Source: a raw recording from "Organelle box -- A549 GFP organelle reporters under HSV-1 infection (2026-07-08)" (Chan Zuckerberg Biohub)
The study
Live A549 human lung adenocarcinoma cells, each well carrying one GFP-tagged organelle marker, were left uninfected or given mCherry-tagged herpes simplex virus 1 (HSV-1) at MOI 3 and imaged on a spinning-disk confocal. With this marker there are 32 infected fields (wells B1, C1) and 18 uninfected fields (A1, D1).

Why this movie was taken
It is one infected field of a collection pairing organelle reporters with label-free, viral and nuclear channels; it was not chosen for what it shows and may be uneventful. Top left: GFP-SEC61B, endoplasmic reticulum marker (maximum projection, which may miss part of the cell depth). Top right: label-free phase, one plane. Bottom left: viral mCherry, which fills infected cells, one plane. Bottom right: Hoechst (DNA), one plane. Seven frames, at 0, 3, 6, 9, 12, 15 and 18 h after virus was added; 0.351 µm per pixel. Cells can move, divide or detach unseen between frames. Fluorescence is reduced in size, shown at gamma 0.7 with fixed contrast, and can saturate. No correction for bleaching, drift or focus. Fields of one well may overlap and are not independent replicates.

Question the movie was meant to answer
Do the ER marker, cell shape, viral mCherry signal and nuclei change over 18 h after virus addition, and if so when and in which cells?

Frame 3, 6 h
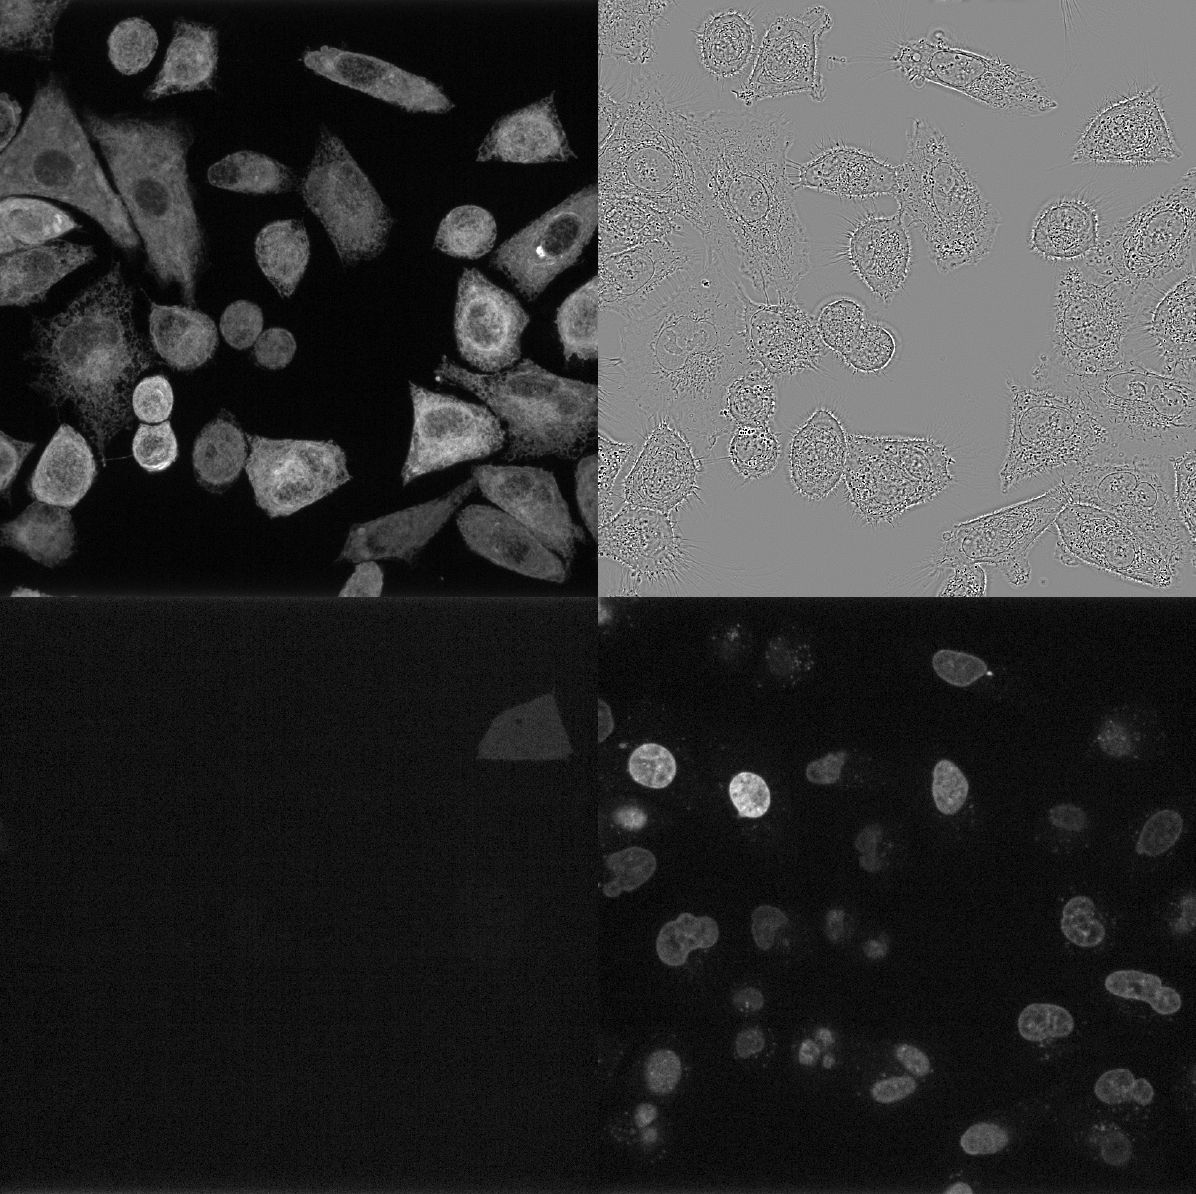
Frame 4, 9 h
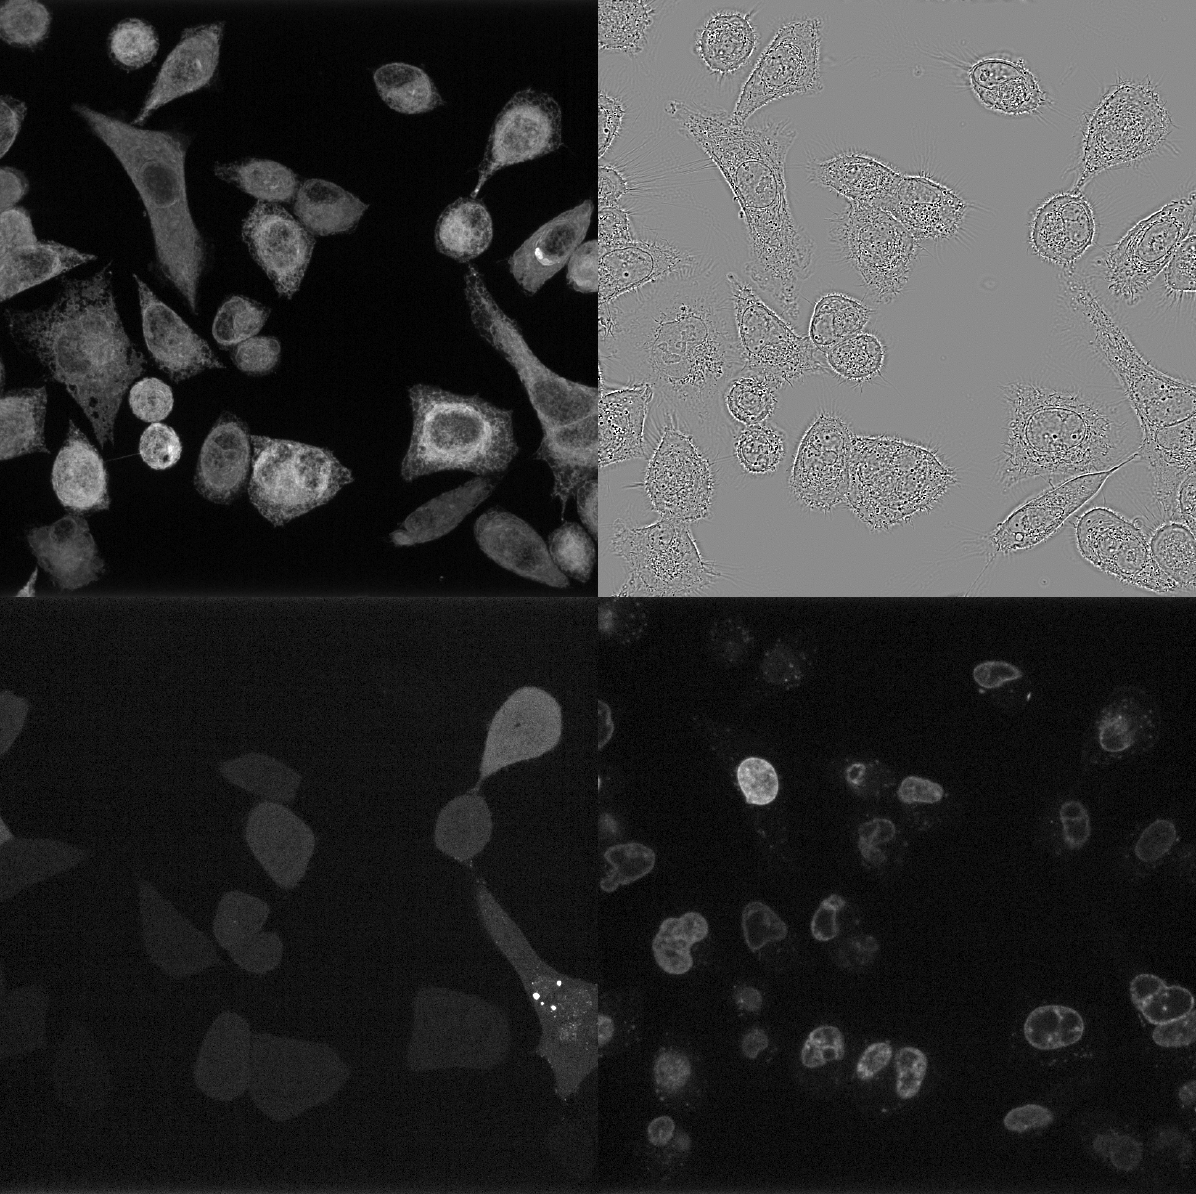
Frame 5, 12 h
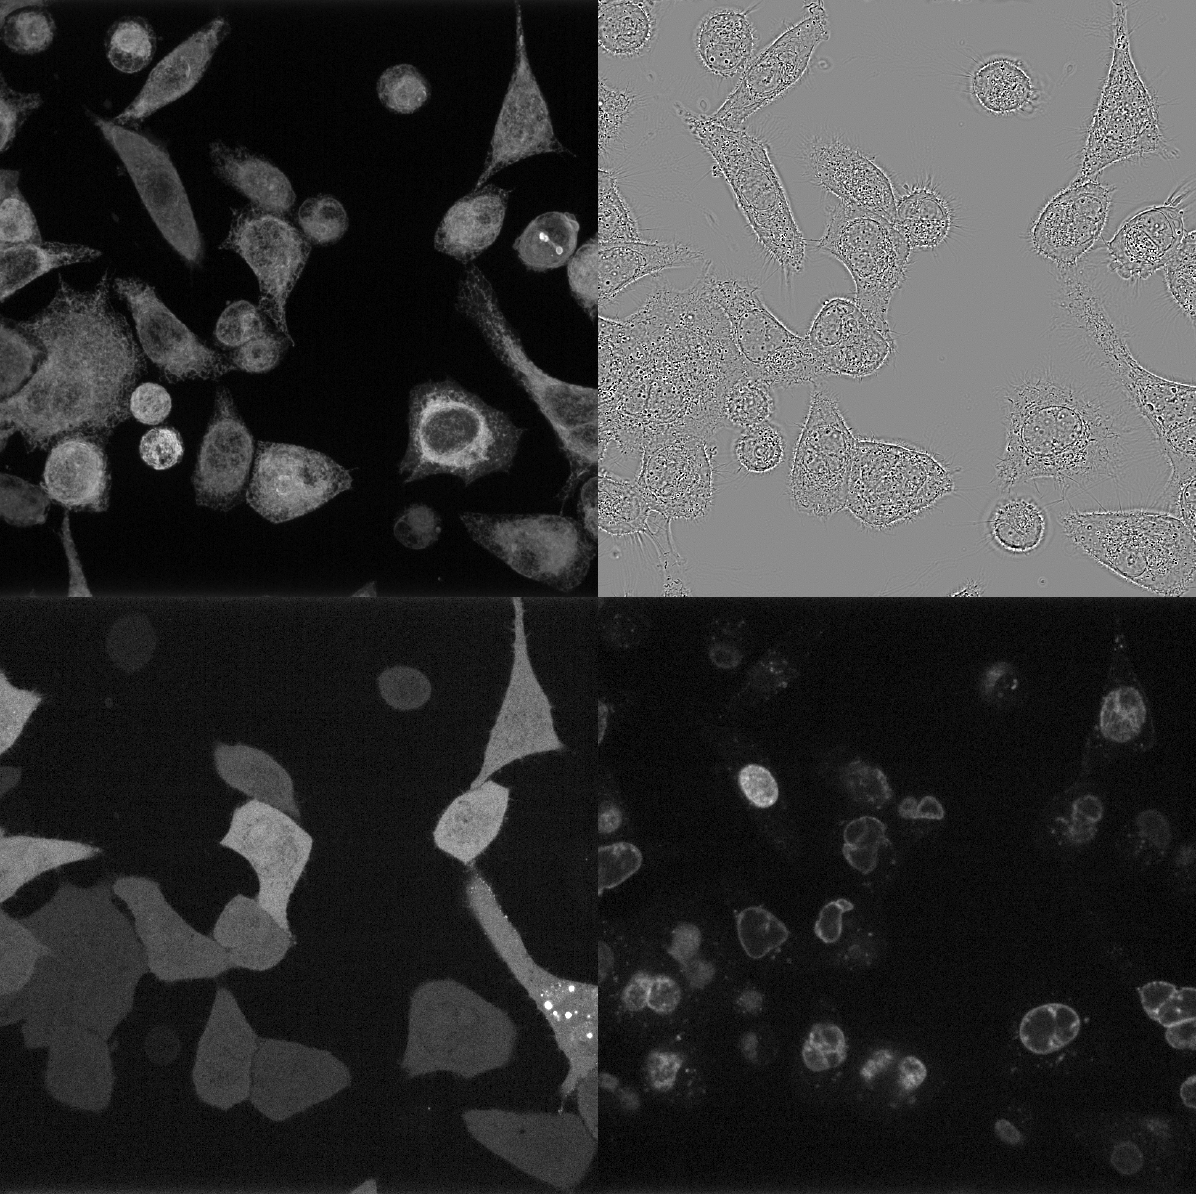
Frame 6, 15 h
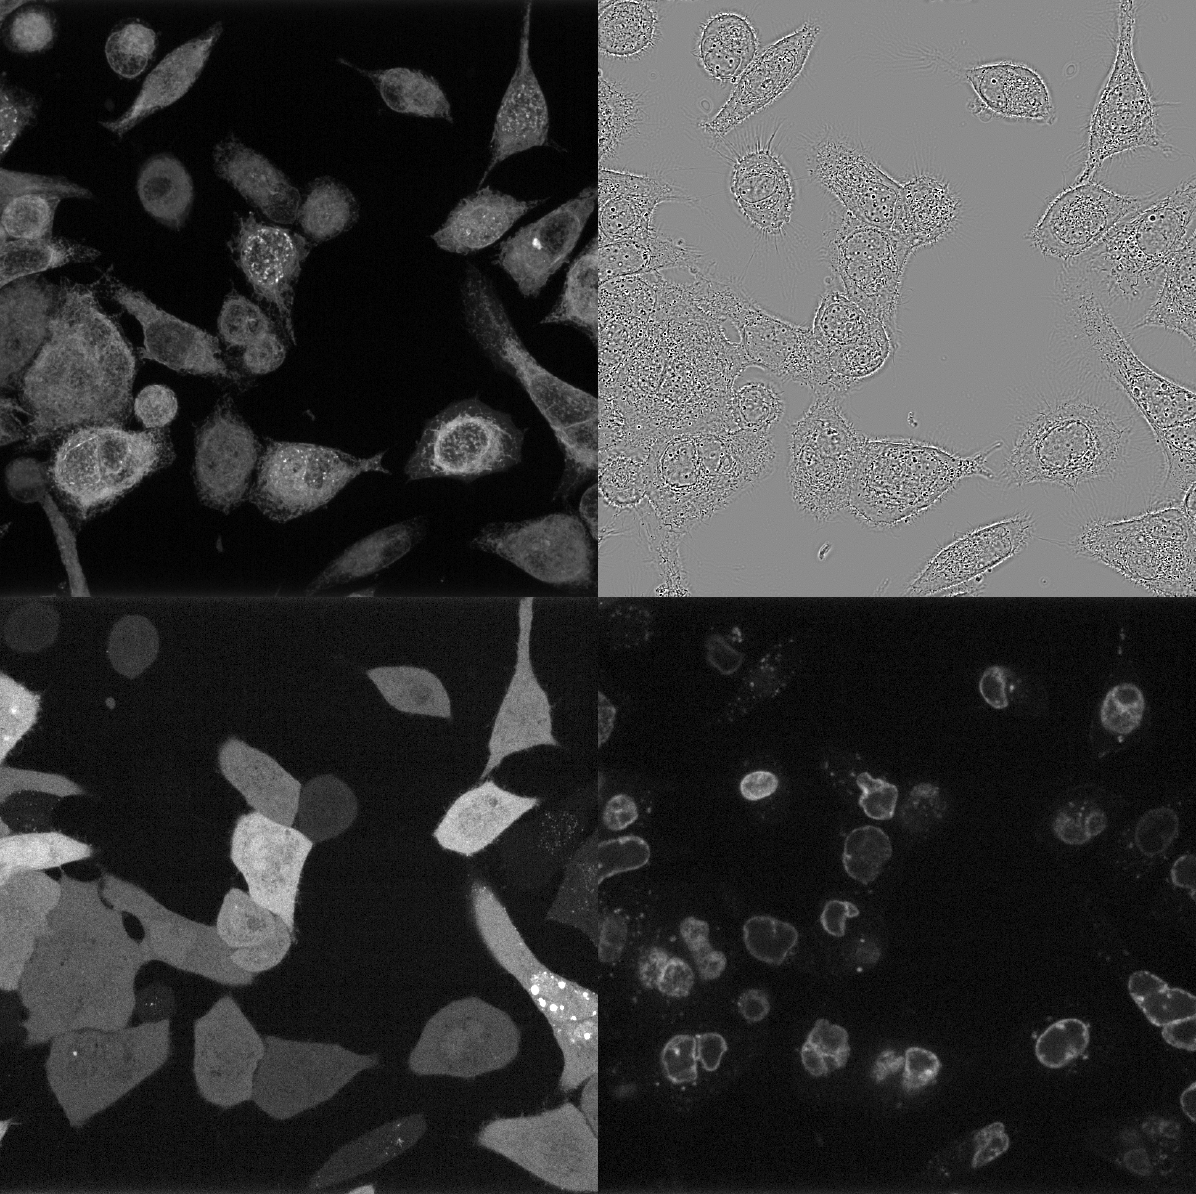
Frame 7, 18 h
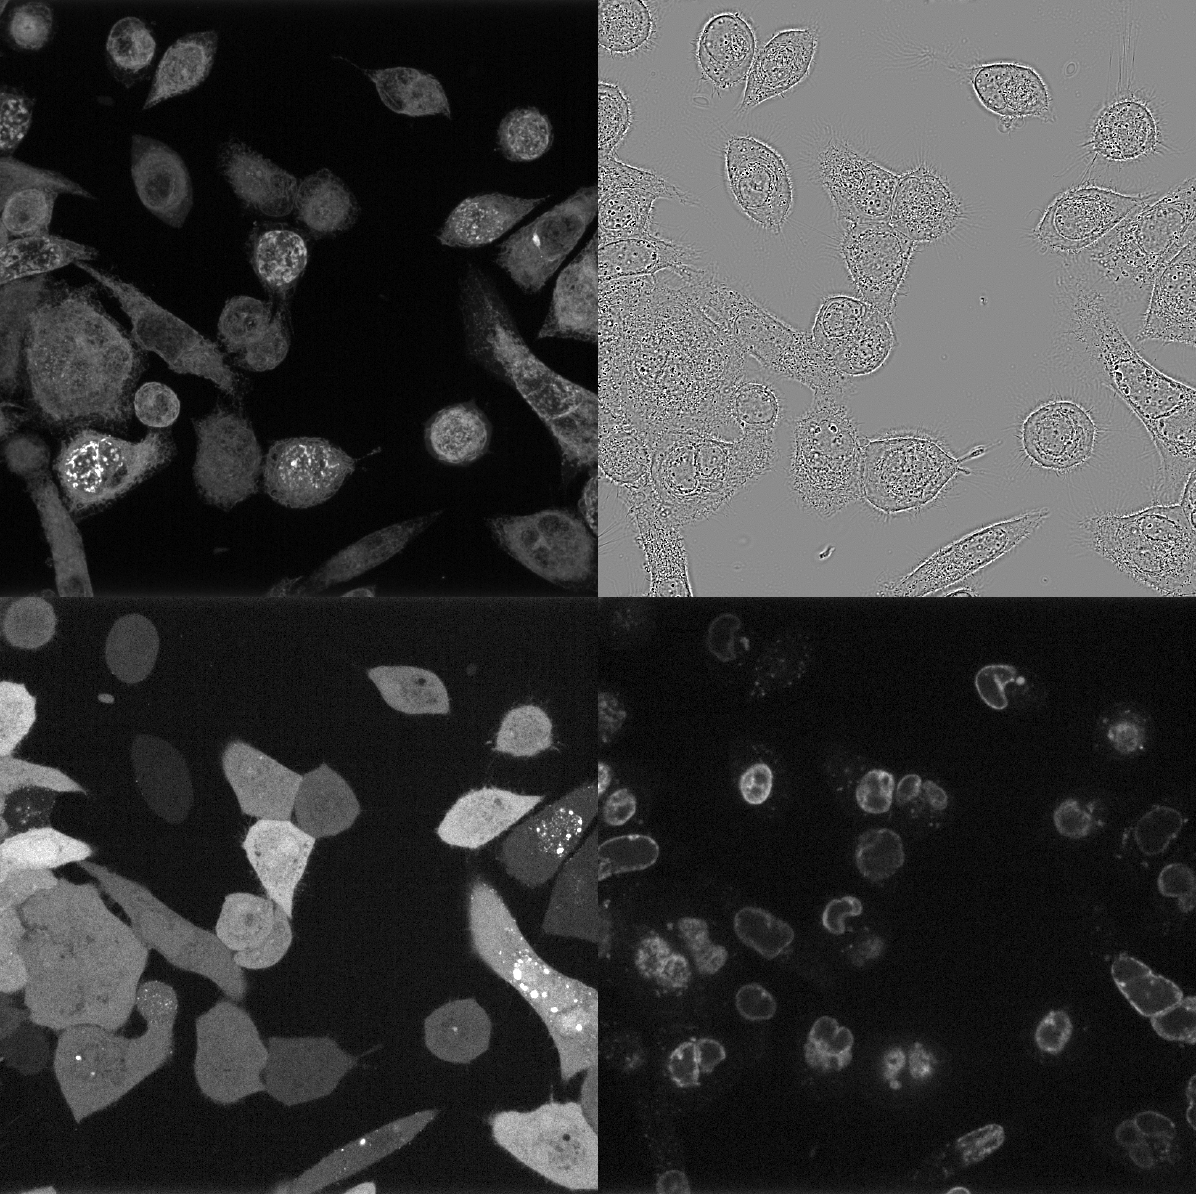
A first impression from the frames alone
SEC61B gathers over the nucleus while peripheral ER is lost and cytoplasm stays spread. Frames: puncta appear over the nucleus at 15 h. By 18 h a bright SEC61B ball matches the nucleus in place and size, while mCherry still fills an angular cell outline. The cytoplasm has therefore not shrunk to the nucleus with the ER. Knowledge: nuclear membranes expand in HSV-1 infection. Inference: ER membrane or translocon is redistributed to the nuclear envelope, or peripheral ER is lost separately. A maximum projection cannot separate envelope, intranuclear folds and ER lying above the nucleus.

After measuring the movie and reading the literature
ER marker clumps over nucleus in herpes-infected cells
Late in herpes infection about one cell in seven shows bright clumps of an endoplasmic reticulum marker over its nucleus, and in a few of these, including the cell studied here, the marker also fades from the rest of the cell.

What could not be tested comes first. The GFP panel is a maximum projection, so the depth of the signal is unknown; there is no second ER marker and no lamin marker. And the test of whether nuclear patches go together with peripheral ER loss across cells came out negative.

The first reader's cell is real. At 12 h it has an ordinary reticular ER. At 15 h SEC61B lies in bright puncta across and around the nucleus, and at 18 h in coarser patches matching the Hoechst outline. The share of projected GFP over the nucleus goes from 0.59 to 0.72 to 0.89. GFP in the mCherry-positive cytoplasm falls from 26.9 to 6.2 while mCherry there does not fall. The cell also contracts (2487 to 1443 px of cytoplasm), so 'stays spread' is only partly right.

Patches recur. I judge 14 cells genuine among 96 segmented infected nuclei at 18 h, in 4 of 4 infected movies, counting this one, and from both wells. None of the hits in two uninfected movies is of this kind. The judging was not blinded, and two infected wells against two uninfected is the real sample size. Five of the 14 also have a nucleus-to-periphery ratio of 3 or more, one of them a round cell. But 12 of 67 non-granular infected nuclei reach that ratio too (p = 0.34), so clumping and peripheral loss are not shown to be one process. Patchiness has no detected relation to mCherry (rho 0.12, p = 0.29).

The interpretation is partly supported. Accumulation at the nuclear envelope fits the contour and the 15 h rim, but projection could make ER above the nucleus look the same, and a rounding cell raises the ratio by itself. Projection would not by itself turn a reticular ER into puncta and patches. Redistribution is not shown: projected signal over the nucleus barely rises (about 129k to 140k) while the periphery loses about 72k. Projected sums are not true totals, and GFP also falls by about a fifth in uninfected fields.

The record reports no result. The nearest paper opened is a review stating that HSV-1 compresses the ER round the nuclear envelope and that UL34-null virus does not; its source could not be opened. In another paper VAPB moves modestly to the envelope while calnexin does not. What remains as new is narrow: the live timing of SEC61B foci that coarsen over the nucleus in a minority of infected cells. Cause and mechanism are untested. The archive's z-stacks are the next step.

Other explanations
1. Intranuclear folds or inner-membrane proliferation carrying SEC61B: about 30%, overlapping with the best explanation. For: patches fill the nuclear disc and coarsen. Against: no depth information; the folds in the paper I read are in Us3-null virus.
2. Compact cytoplasmic ER above or below the nucleus, made to look nuclear by the maximum projection: about 20%. For: projection, and cells thicken as they round. Against: contour match and rim at 15 h in the target cell. Not excluded.
3. Cell contraction or rounding explaining the nucleus/periphery ratio: about 25% for the ratio, low for the patches. For: 12 of 67 non-granular infected nuclei also reach 3 or more; one of the five strong patch cells (B1_3, 460,564) is a round cell; the target cell's cytoplasm shrinks. Against: GFP falls about fourfold inside the target cell's mCherry-positive cytoplasm while mCherry does not.
4. Cell death or ER fragmentation: about 10%. Against: the target cell stays attached, keeps mCherry and an intact nuclear border.
5. Display, bleaching or bleed-through: about 3%. Uninfected field GFP also falls (46.7 to 38.5; 43.9 to 35.2), which can explain part of the total loss but not the change of pattern.

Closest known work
Nearest paper opened: PMC8146395 (review, passages read): HSV-1 causes ER compression around the nuclear envelope at the ultrastructural level; UL34-null virus instead gives cytoplasmic dispersion. Same direction; the passages do not mention SEC61B, patches or single-cell timing.
- Its source, Maeda et al. 2017 J Virol, PMC5446647: tried, not openly readable, so it may already show part of this.
- PMC9262197 (passages read): lists condensation of the ER around the nuclear rim as known.
- PMC6406291 (passages read): VAPB NE:ER rises from 1.18 to 1.80 by 16 h, calnexin unchanged. Differs: modest shift, and a second ER marker did not move.
- PMC6681629 (passages read): nuclear membrane folds in Us3-null infection, by electron microscopy.
- PMC6080407 (passages read): ER-Golgi continuity in HSV-1; no patch pattern in those passages.
- PMC8402719 (opened): no match for Sec61 or puncta.
- PMC7948757 (opening passages only): its ER result was not reached.
- PMC4471197, PMC8412291, PMC12548478: seen in search only, not opened.
What is left as new: live timing of SEC61B puncta that coarsen into patches over the nucleus in a minority of infected cells.

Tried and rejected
- Automatic Hoechst segmentation of the target cell leaked into a neighbour at 12 and 15 h; replaced by hand-drawn outlines.
- Granularity score: imperfect. 4 of 18 cells shown at 18 h are false, all 18 early or uninfected hits are false, and weak cases are missed.
- Coupling of patches to peripheral loss: not supported (5/18 against 12/67, p = 0.34). Median ratio 2.4 granular, 1.89 non-granular infected, 1.11 uninfected. Infected periphery was defined by mCherry and uninfected by GFP, which biases the infected values upwards; some very high ratios may come from this (non-granular maximum 20.5).
- With a GFP-defined ring the 18 h medians are closer: 1.52, 1.15, 0.96, range 0.8-8.1 in granular nuclei.
- Relation to mCherry: rho -0.04 to 0.38 per field, 0.12 pooled, none significant.

